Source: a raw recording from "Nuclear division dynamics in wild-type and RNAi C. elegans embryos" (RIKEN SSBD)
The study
A collection of 3D time-lapse recordings of early C. elegans embryos, either wild type (N2) or with one gene silenced by RNAi, made to measure nuclear division dynamics.

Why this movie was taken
It is one recording of many, one of two listed here for RNAi of gars-1 (T10F2.1, a glycyl-tRNA synthetase gene); wild-type recordings are in the same collection. It was not chosen for what it shows and may be uneventful. Imaging is label-free DIC: no fluorescent marker, and grey levels reflect optical gradients, not the amount of any molecule. The six panels (three across, two down) are six focal planes of the same embryo at the same time, 3.5 µm apart, in reading order, so a nucleus can pass from one panel to the next; they are not six embryos. Scale 0.158 µm per pixel. 180 frames, 40 s apart, 0 to 119.3 min; time zero is the start of recording, and time since fertilisation is not recorded. Anterior is not marked. RNAi was done before filming; no treatment during filming is stated. Each frame was shrunk and divided by its median brightness, so absolute brightness cannot be compared between frames. 26 frames are missing and appear black; these gaps are not biological events.

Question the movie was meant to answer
When and where do nuclei divide in an embryo after gars-1 RNAi, and does this differ from wild type?

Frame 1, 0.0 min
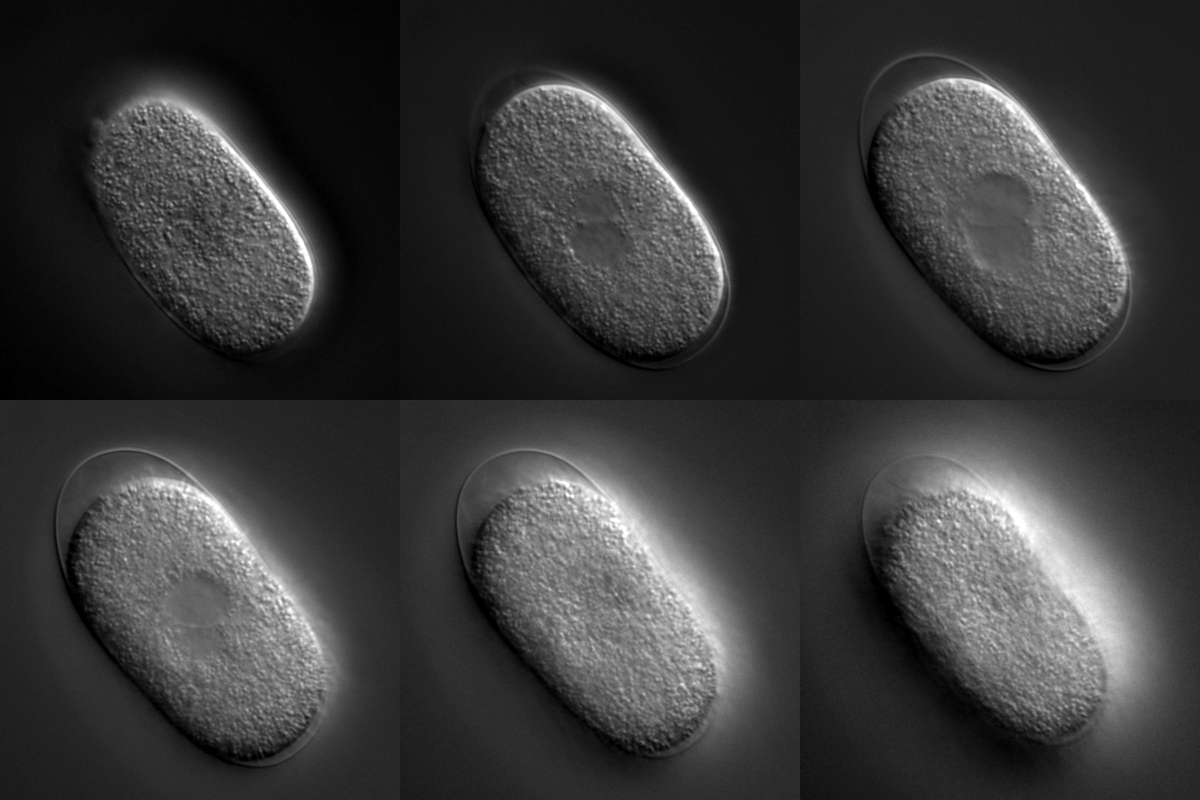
The system is a one-cell *C. elegans* embryo, a zygote inside its eggshell, with sperm- and egg-derived pronuclei about to share their first mitosis. Normally the pronuclei meet, and the sperm-derived centrosomes and their microtubules move the pair to the cell centre and turn it so that the spindle lies along the long axis. PAR polarity then makes the first division unequal, giving a larger anterior AB and a smaller posterior P1, which divides after AB.

GARS-1 loads glycine onto its tRNA, so depleting it should limit protein synthesis. The embryo starts with maternal proteins but must still make some, including cyclins, so RNAi could slow its cycles; it could also have acted earlier, while the mother made the egg. The recording tests when and where nuclei divide.

Here the pronuclei have already met near mid-length: two smooth, yolk-free discs press together along a sharp boundary in the middle planes, so both envelopes still appear largely intact and the cell is probably in late prophase. Their boundary is oblique to the long axis, suggesting that rotation is unfinished, although the centrosomes are not clearly resolved. No furrow is present. The cell leaves a wide space at one end of the shell, but that alone does not identify anterior or show an RNAi effect.

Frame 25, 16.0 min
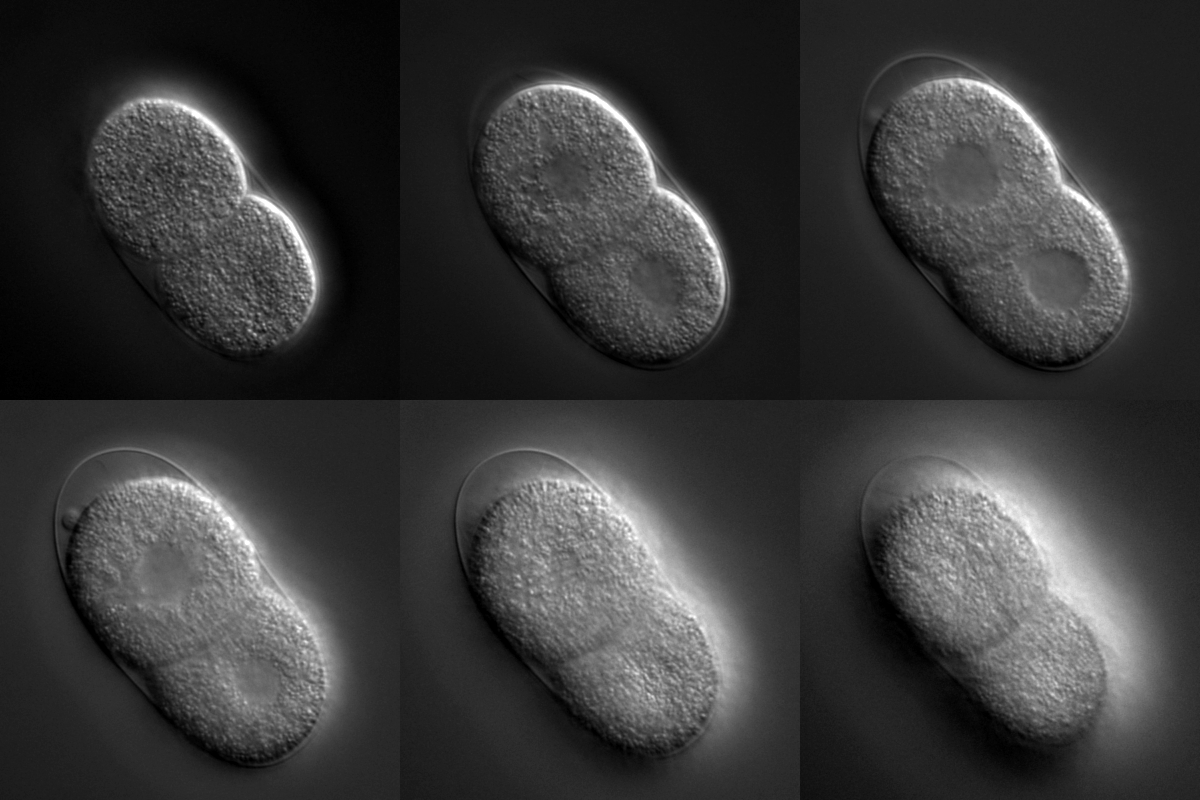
The zygote has completed its first mitosis and unequal cleavage, and both daughters are now well into their next cycle. The pronuclei lost their distinct outlines by 2.7 min, consistent with envelope breakdown and spindle assembly. By 5.3 min the cortex was furrowing, first on one side and later on the other; such one-sided ingression, driven by an actomyosin ring, is also known in wild-type zygotes. The membrane now separates a larger cell from a smaller one, so PAR-dependent spindle displacement probably worked. The larger cell is probably AB, making the wide shell space anterior; a small body there, probably a polar body, fits.

Round nuclei were clear in both cells by 10.7 min and then enlarged as they imported protein. The P1 nucleus has moved from near the posterior cortex toward its cell's centre. Its edge remains crisp while AB's looks softer, perhaps because AB is nearer mitosis, though focus could contribute. Nothing here yet shows a gross division defect; subtle slowing needs wild-type timings.

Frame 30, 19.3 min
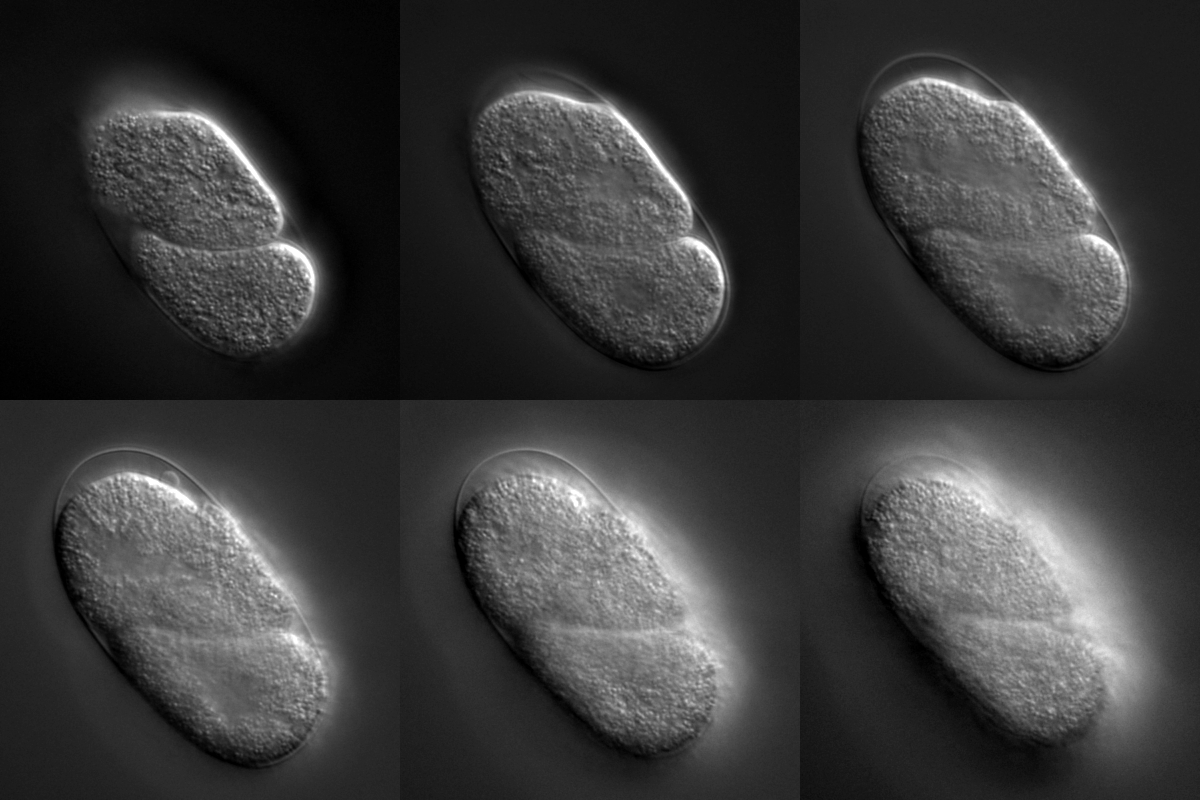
AB has entered mitosis ahead of P1 and is now probably in anaphase, as asynchronous second divisions normally require. AB's nuclear outline was gone by about 17.3 min, consistent with envelope breakdown, and by 18.7 min a yolk-poor zone stretched across the cell, oblique to the embryo's long axis, marking the likely spindle region. P1 kept a distinct nucleus to about 18.7 min; its outline is now irregular and blurred, so its envelope is probably just breaking down, roughly two minutes later.

AB's shape changed mostly in the last 40 seconds. As its spindle presumably elongated inside the confining shell, AB pushed into the anterior space and slid posteriorly along one flank, tilting its contact with P1. In wild type such skewing helps place ABa anteriorly and ABp dorsally. The polar body moved with AB's surface. A flattened-to-concave anterior flank may be an early furrow. AB–P1 asynchrony therefore persists after gars-1 RNAi.

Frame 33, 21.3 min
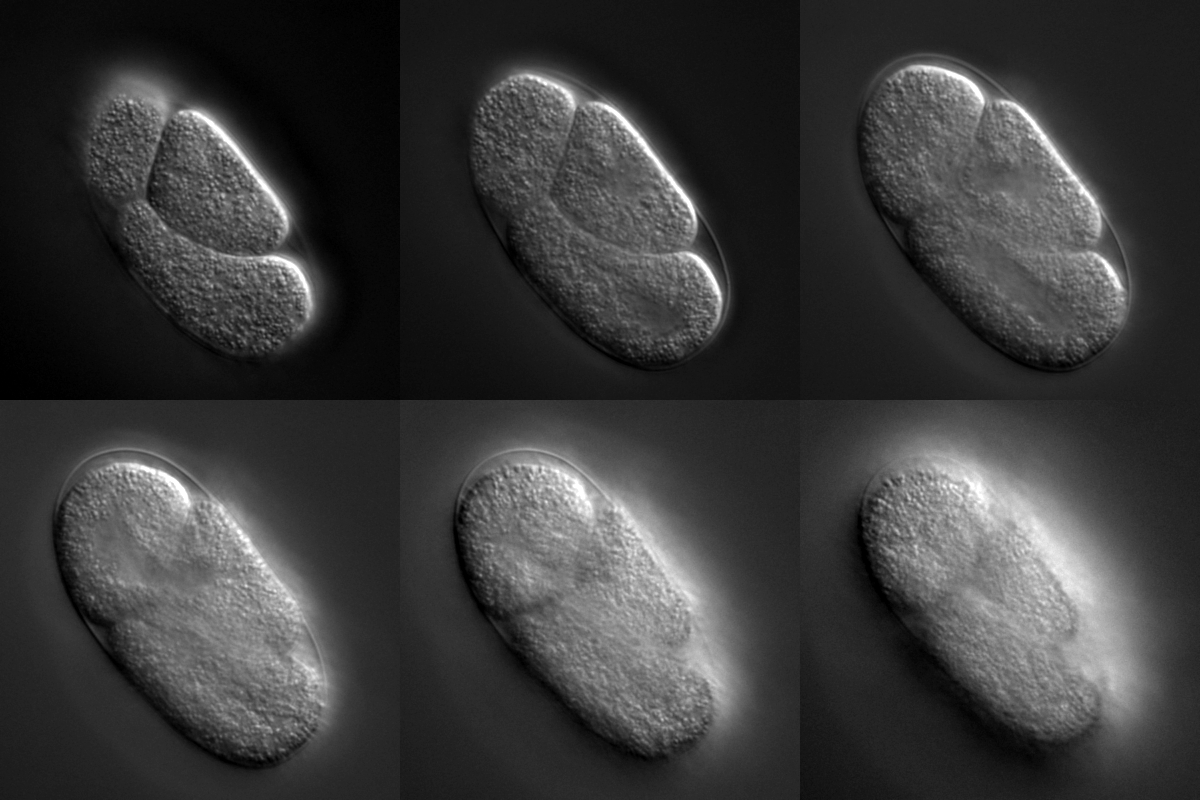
AB is dividing into ABa and ABp, while P1 has gone on to assemble its spindle. By 20.0 min the anterior concavity had deepened into a cleft, supporting the earlier reading of a furrow, and a second indentation had opened on the far side near P1. By 21.3 min a straight membrane fully separates the daughters in the upper planes. In the middle planes it reaches only partway, and yolk-poor cytoplasm, probably the spindle midzone, still seems to link them, so the actomyosin ring has probably not finished closing.

As ABp settles back along one flank, P1 stretches forward along the other to touch ABa, making the staggered packing that normally precedes the four-cell rhombus. P1's oval clear area has become a long zone roughly along the embryo's axis, so its spindle has probably aligned for metaphase or early anaphase; P1 has no furrow yet. Both the division order and P1's lengthwise axis look normal after gars-1 RNAi.

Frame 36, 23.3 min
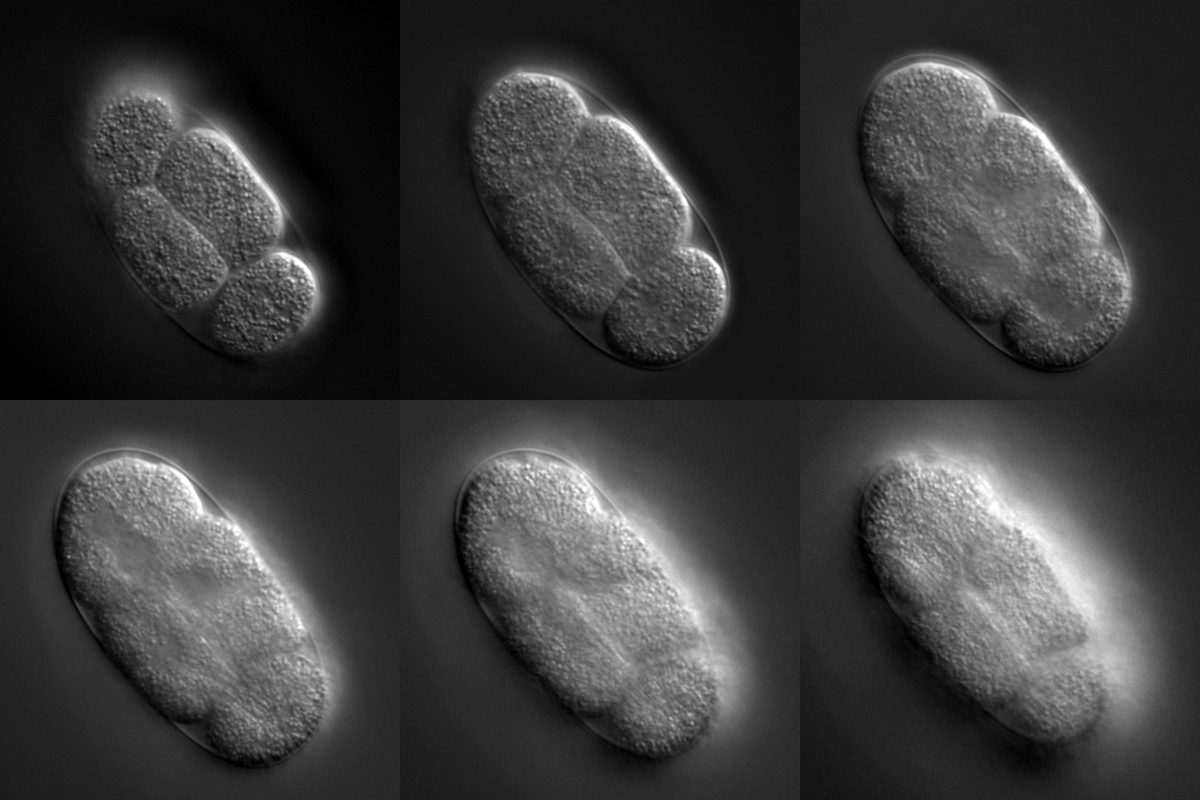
P1 has divided into EMS and P2, bringing the embryo to the four-cell stage. At 22.0 min P1's spindle region was a long, yolk-poor streak along the embryo's axis, consistent with anaphase, and its cortex was bending inward beside ABp. By 22.7 min a membrane separated the daughters in the upper planes, and a notch had opened on the opposite flank. The furrow therefore probably advanced from the ABp side first, although the middle planes do not show whether the actomyosin ring has fully closed.

P2 has rounded up as the smaller posterior cell, so P1's division was unequal, as its PAR polarity normally requires. EMS lies along the flank opposite ABp, which marks that side as ventral. P2 now touches both ABp and EMS; in wild type these contacts carry Notch signals to ABp and Wnt signals to EMS, though signalling itself is not visible here.

P1 furrowed roughly two minutes after AB, preserving their earlier mitotic lag.

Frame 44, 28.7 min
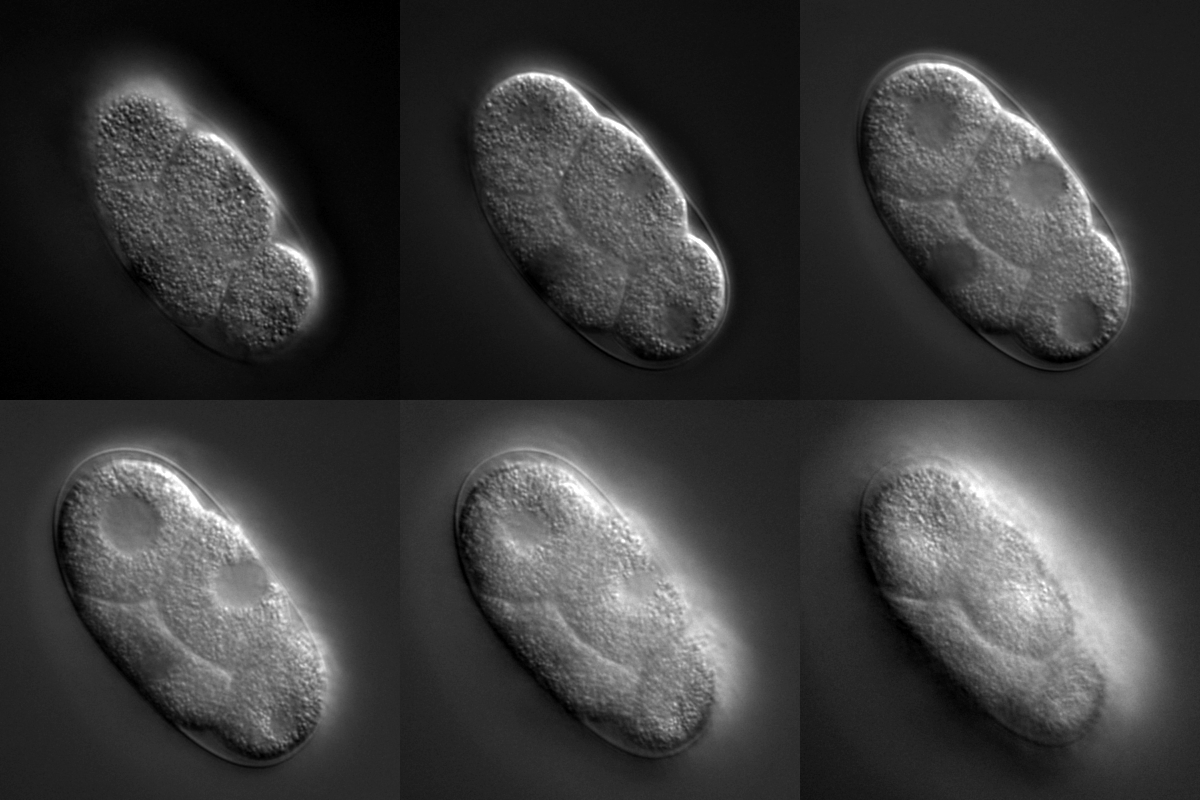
The four-cell embryo has returned to interphase, with one nucleus rebuilt in each cell. AB's daughters still lead: ABa already holds a roughly rounded, yolk-free area at 24.0 min, while P2's clear zone remains irregular. Round nuclei are visible in all four cells by 26.0 min, then generally become larger and sharper, consistent with decondensing chromatin and nuclear import. Wild-type embryos replicate DNA during such short cycles, but DIC cannot show replication. One nucleus per cell argues against gross segregation failure, though not against subtle errors.

Membranes now run continuously between cells in the middle planes, so both cleavages have probably closed. As mitotic rounding relaxes, the cells flatten together: the clefts around P2 become shallower, and EMS curves around ABp. EMS's nucleus shifts toward its ventral, outer cortex, probably through microtubule-dependent centrosome positioning, though the centrosomes are not clear. No spindle or furrow is visible yet, so gars-1 RNAi may still lengthen this cycle.

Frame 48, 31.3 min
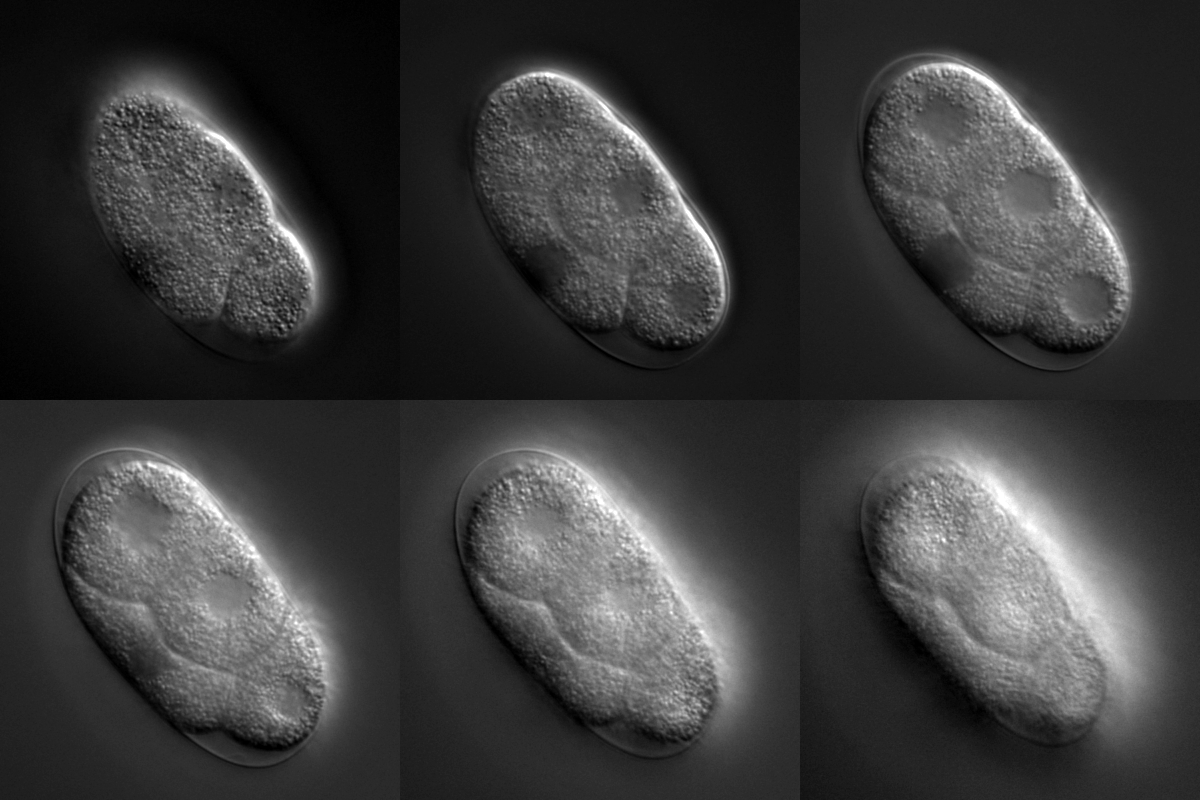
ABa and ABp are probably approaching mitosis together, ahead of EMS and P2. Their nuclei were crisp, round discs at 28.7 min. By 31.3 min they are still large and largely whole, but yolk granules blur their edges in some middle planes, as expected shortly before the envelopes break down; no spindle is present. P2 keeps a rounded nucleus with a sharp rim, and EMS's stays whole against the ventral cortex. AB lost its envelope near 17.3 min, so its daughters have now spent at least 14 minutes without losing theirs, much like the gap between zygote and AB breakdown. That gives no sign so far of progressive slowing after gars-1 RNAi, but wild-type timings are still needed.

The cells are also repacking. The dorsal clefts beside ABp flatten, while ABa leaves more space at the anterior shell and the EMS–P2 notch opens ventrally. The ABa–ABp boundary fades in the middle planes, probably because the contact has tilted rather than because the cells fused.

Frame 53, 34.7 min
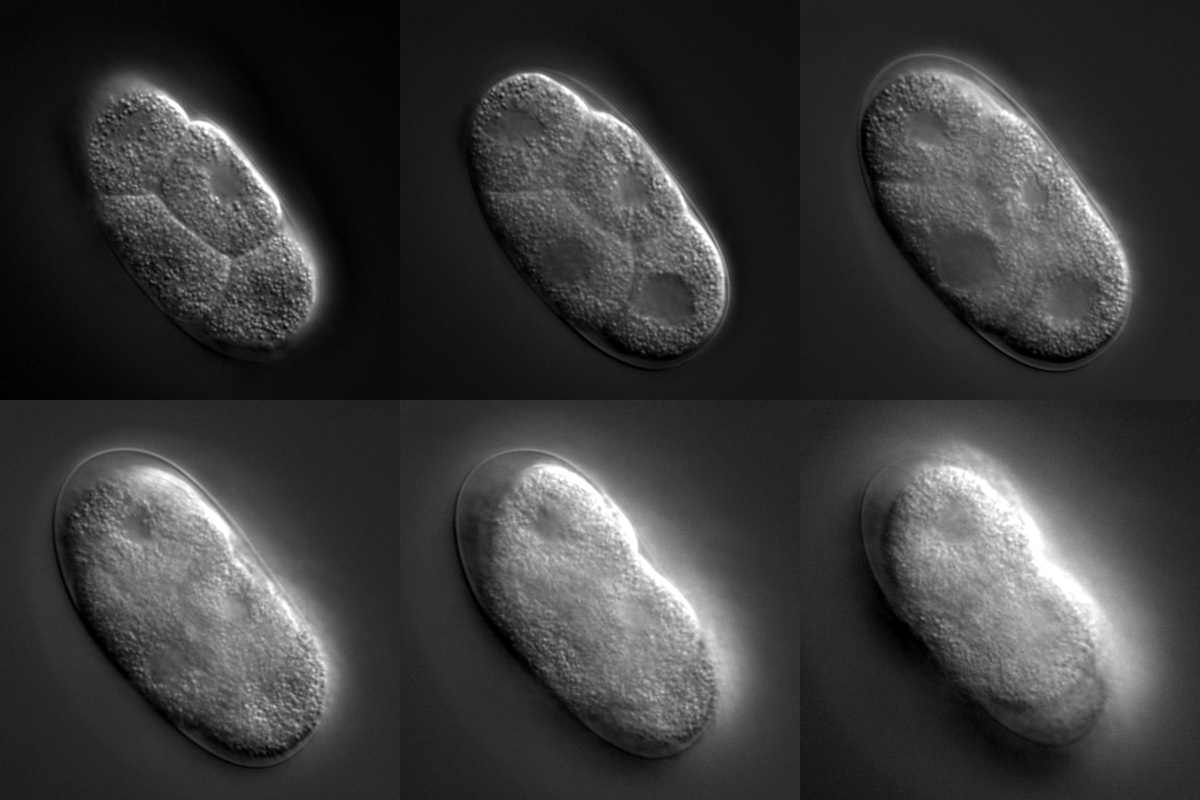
ABa and ABp are now probably in anaphase, with spindles steep to the focal planes, while EMS and P2 remain before envelope breakdown. The AB daughters' round nuclei have given way to small, irregular yolk-free areas in the upper planes, and ABa also has a clear area in the deepest planes, as expected if spindle material spans its depth. In wild type these cells divide roughly left–right, so their furrows would be hard to see from this angle; none is resolved yet.

From 33.3 min both cells round up, and a dorsal cleft deepens between them. The cleft marks their existing contact, whose membrane is clear again in the upper planes, supporting the view that they had not fused. Elongation through the depth probably shifts their neighbours, though some rolling of the embryo could contribute.

EMS's intact nucleus has left the ventral cortex for the cell interior, probably through microtubule-driven centration, and P2's remains sharply rimmed. The AB lineage's lead therefore persists after gars-1 RNAi.

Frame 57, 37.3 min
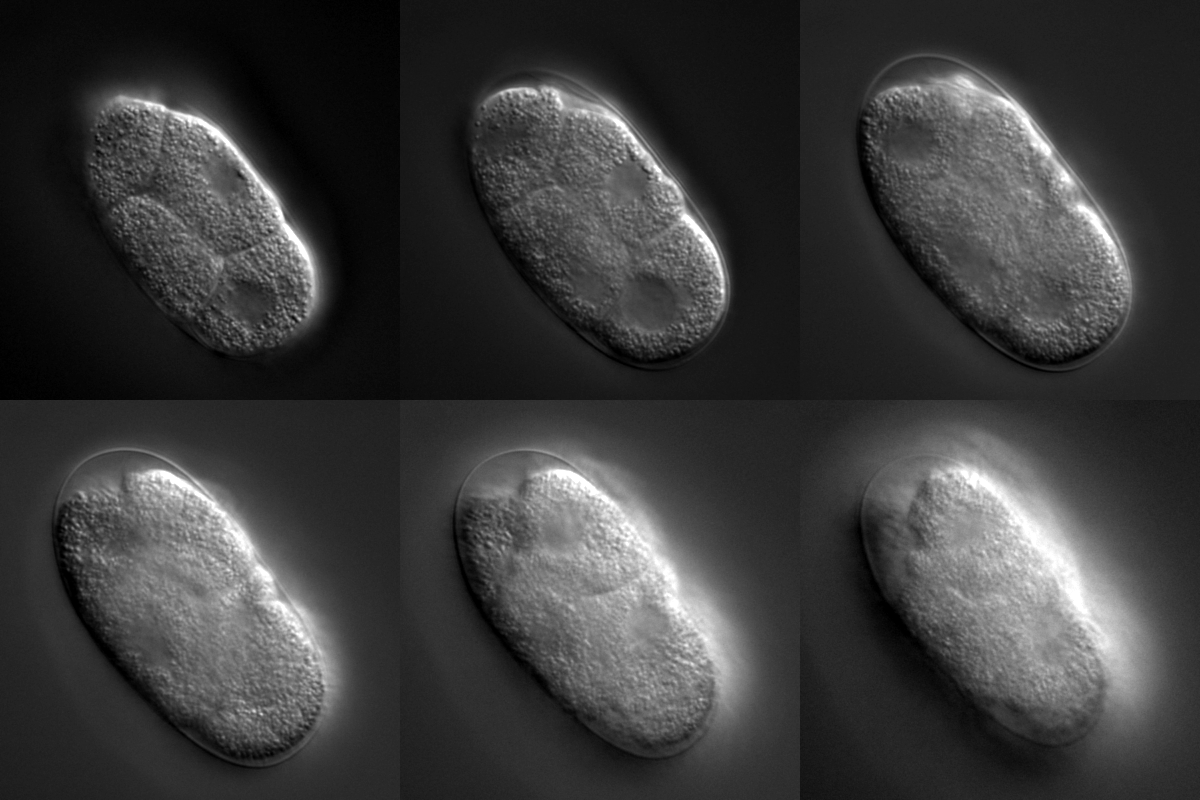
ABa and ABp are probably in telophase and cleaving, while EMS has just entered mitosis. Each AB cell now has yolk-free areas in both the upper and the deep planes, about 10 µm apart, consistent with daughter nuclei re-forming at opposite spindle ends. This supports the earlier reading of steep, roughly left–right anaphase spindles. From 36.7 min, an anterior notch separates the upper, ventrally leaning part of ABa from its deeper, more dorsal part, probably its cleavage furrow. ABp's furrow remains unresolved, and neither closure is certain. The offset resembles the skew that gives wild-type embryos left–right asymmetry.

EMS's nucleus loses its outline between about 35.3 and 36.7 min, leaving diffuse clear areas as its envelope breaks down. That is roughly three to four minutes after the AB daughters lost theirs near 33 min, against about two minutes between AB and P1. Widening asynchrony also occurs in wild type, so it is not by itself a gars-1 effect. P2 still keeps a sharply rimmed nucleus, so the order remains AB daughters, EMS, then P2.

